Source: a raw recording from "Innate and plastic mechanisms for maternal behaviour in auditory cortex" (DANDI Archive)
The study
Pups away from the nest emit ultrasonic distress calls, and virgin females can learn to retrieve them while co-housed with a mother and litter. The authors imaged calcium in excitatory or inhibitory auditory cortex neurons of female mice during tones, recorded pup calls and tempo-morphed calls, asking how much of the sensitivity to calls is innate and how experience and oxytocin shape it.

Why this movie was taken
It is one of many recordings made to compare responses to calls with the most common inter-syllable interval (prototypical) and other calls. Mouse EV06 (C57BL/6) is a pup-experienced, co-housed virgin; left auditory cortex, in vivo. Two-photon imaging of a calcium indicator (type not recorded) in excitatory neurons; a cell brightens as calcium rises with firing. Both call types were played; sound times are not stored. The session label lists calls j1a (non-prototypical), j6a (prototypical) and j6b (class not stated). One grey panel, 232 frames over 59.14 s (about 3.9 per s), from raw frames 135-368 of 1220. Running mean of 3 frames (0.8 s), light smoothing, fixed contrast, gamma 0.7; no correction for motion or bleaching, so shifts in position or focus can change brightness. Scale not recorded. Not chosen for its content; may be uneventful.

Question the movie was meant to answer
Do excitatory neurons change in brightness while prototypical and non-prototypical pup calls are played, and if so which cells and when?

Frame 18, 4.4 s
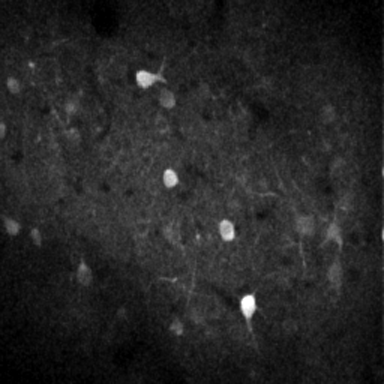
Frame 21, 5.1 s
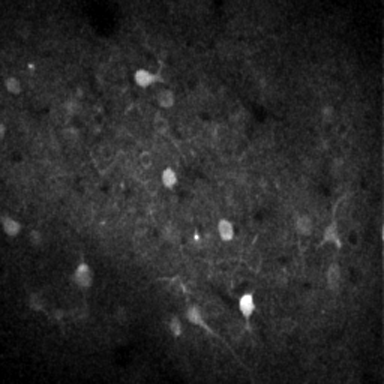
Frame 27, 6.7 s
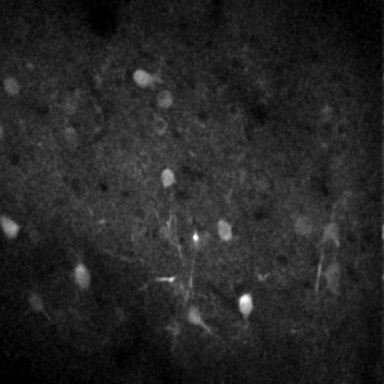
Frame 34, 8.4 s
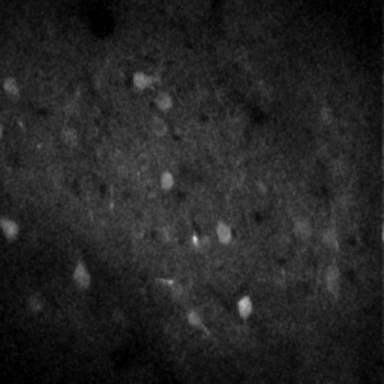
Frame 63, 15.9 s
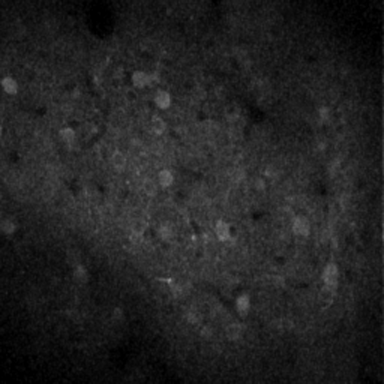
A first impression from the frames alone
A short process is lit before each clear burst of the tapered neuron and often on its own. Seen: this segment is lit at 4.4-4.9 s before the tapered soma is bright at 5.1 s, at 26.9 s before 27.6 s, and at 57.3 s before 58.4 s. It is also lit near 45-48 s, when the tapered cell is at most faint, and near 10 and 15 s with no clear somatic burst. At 4.9-5.1 s its lit course bends toward that soma. Inference: it may be a dendrite with local calcium events (synaptic or dendritic spikes) that sometimes precede somatic firing. Because it is active often, preceding three bursts could be chance, and it may belong to another cell.

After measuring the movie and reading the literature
Flashing process probably belongs to a hidden neuron
A short nerve process lit up before all three bursts of a nearby cell body, but before only 5 of 10 bursts (about chance) in two more recordings of the same field, where it flashed with a separate set of branches, so it probably belongs to another, out-of-focus neuron.

What cannot be tested comes first: there is no depth stack, no sound timing and no access to the full raw recording, so which cell owns the process is inferred from activity alone, in one field of one mouse.

In the main movie a short process beside a tapered neuron is lit before each of that neuron's three bursts (3 of 3; leads 0.8, 0.8 and 2.0 s). It is also active on its own. The observation stands. Frame averaging shifts onsets by about 0.26 s and cannot create it; the short excerpt, with three bursts, can make coincidence look like a rule.

Two other recordings show the same field. There 5 of 10 bursts follow a rise of the process within 2 s, with 3.45 expected (P=0.25), and 1 of 10 within 1 s. Across five detection thresholds the lead was never above chance in these recordings. In the main movie P is 0.048 at 2 s and pooled 0.054; one strict threshold gives 0.036. None is corrected for the windows tried.

Which structures light together says more. In 13 of 13 bursts the tapered soma lights with two of its own processes; the process in question rises in 1 of 13, and in 0 of 4 bursts that began with it near rest. Instead it correlates, in 3 of 3 recordings, with the same five distant fragments and a blur (fragment peaks 0.42-0.75 against a null of at most 0.32). The five hold at 0.49-0.80 when the largest event is left out. In 17 isolated events the soma passed the rise criterion in 0.

Evidence against a tidy story: only 10 of 17 isolated events lit two or more fragments and 6 lit none. These are mostly weak, but some could be local to the process. The blur lies next to the soma. The process was often already raised when bursts began, which can hide a small addition. Unstable cross-correlations gave two low P values with the soma first, not the process. The spur between the two rose in 6 of 13 bursts and is unassigned.

The likeliest reading, about 83%, is a second neuron centred out of focus whose branches cross the plane in pieces. A branch of the tapered cell with its own local events remains possible, at about 7%. Shared responses to calls are untested.

The record says nothing on this, and the source paper could not be opened. The nearest opened paper, PMC6974354, already warns that neighbours' processes can mimic local dendritic signals. Nothing general is new here.

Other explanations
(a) Dendrite of the tapered soma with local events that sometimes precede firing, about 7%. For: closeness; 3 of 3 leads in the main movie; 6 of 17 isolated events light no distant fragment. Against: the lead is at chance in 10 further bursts; in 13 bursts the soma's other two measured processes light every time, this one in 1 of 13; it co-lights with fragments on several sides that do not follow the soma.
(b) Process of a cell that drives the tapered neuron, about 3%. For: pooled P=0.054 at 2 s. Against: pooled P=0.48 at 1 s; 0.8-2 s is far longer than a synaptic delay (established knowledge). Causation is untested.
(c) Both respond to calls at different latencies, about 6%. Cannot be run: sound times missing. Compatible with (and an alternative to coincidence within) the hidden-neuron reading. Against strong sharing: zero-lag r is 0.34, -0.34, 0.25.
(d) Motion, focus or averaging artefact, about 1%. Against: same distributed pattern in 3 of 3 registered recordings, while neighbouring structures follow other time courses.

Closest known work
Nearest: PMC6974354 (opened, passages), V1 layer 5 soma and apical dendrites: strong coupling, and an explicit warning that processes of other labelled neurons can mimic local signals in a single dendrite. Same: that pitfall. Differs: sparse labelling, reconstructed cells, apical compartments, other area.
PMC12121936 (opened, passages): one neuron can appear as disconnected regions in the plane; groups them by activity correlation. Same: the logic used here. Differs: hippocampal axons, checked groups.
PMC6664352 (opened, but the search words matched only its references; abstract): review of soma, axon and dendrite signals.
PMC4697630 (not opened, abstract): mentions local dendritic spikes in vivo, the first reader's idea.
Left as new: nothing general; only the likely assignment of this one segment in this one field.

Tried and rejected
Full-trace cross-correlation, not used as evidence because it is unstable: best lag +1.5 s (segment first, 0.40, P=0.18, a check, unnormalised); -1.0 s (soma first, 0.44, P=0.038) in the main movie and -2.3 s (0.44, P=0.016) in 15980469 when normalised; -0.07, P=1.0 in 15980467. The two low P values point to the soma first and were not corrected; they leave some segment-soma association possible, with the order opposite to the claim.
Prominence detector: missed the truncated last burst; replaced by a rise detector whose small events are approximate.
Spur as a link from segment to soma: r 0.11-0.34 with the soma, 0.15-0.49 with the segment, and its own peak times; but it did rise by more than 0.2 of range in 6 of 13 soma bursts, so whose process the spur is remains open.
Blur lagging the segment by 0-1 frame: too little under 3-frame smoothing to call it a soma.

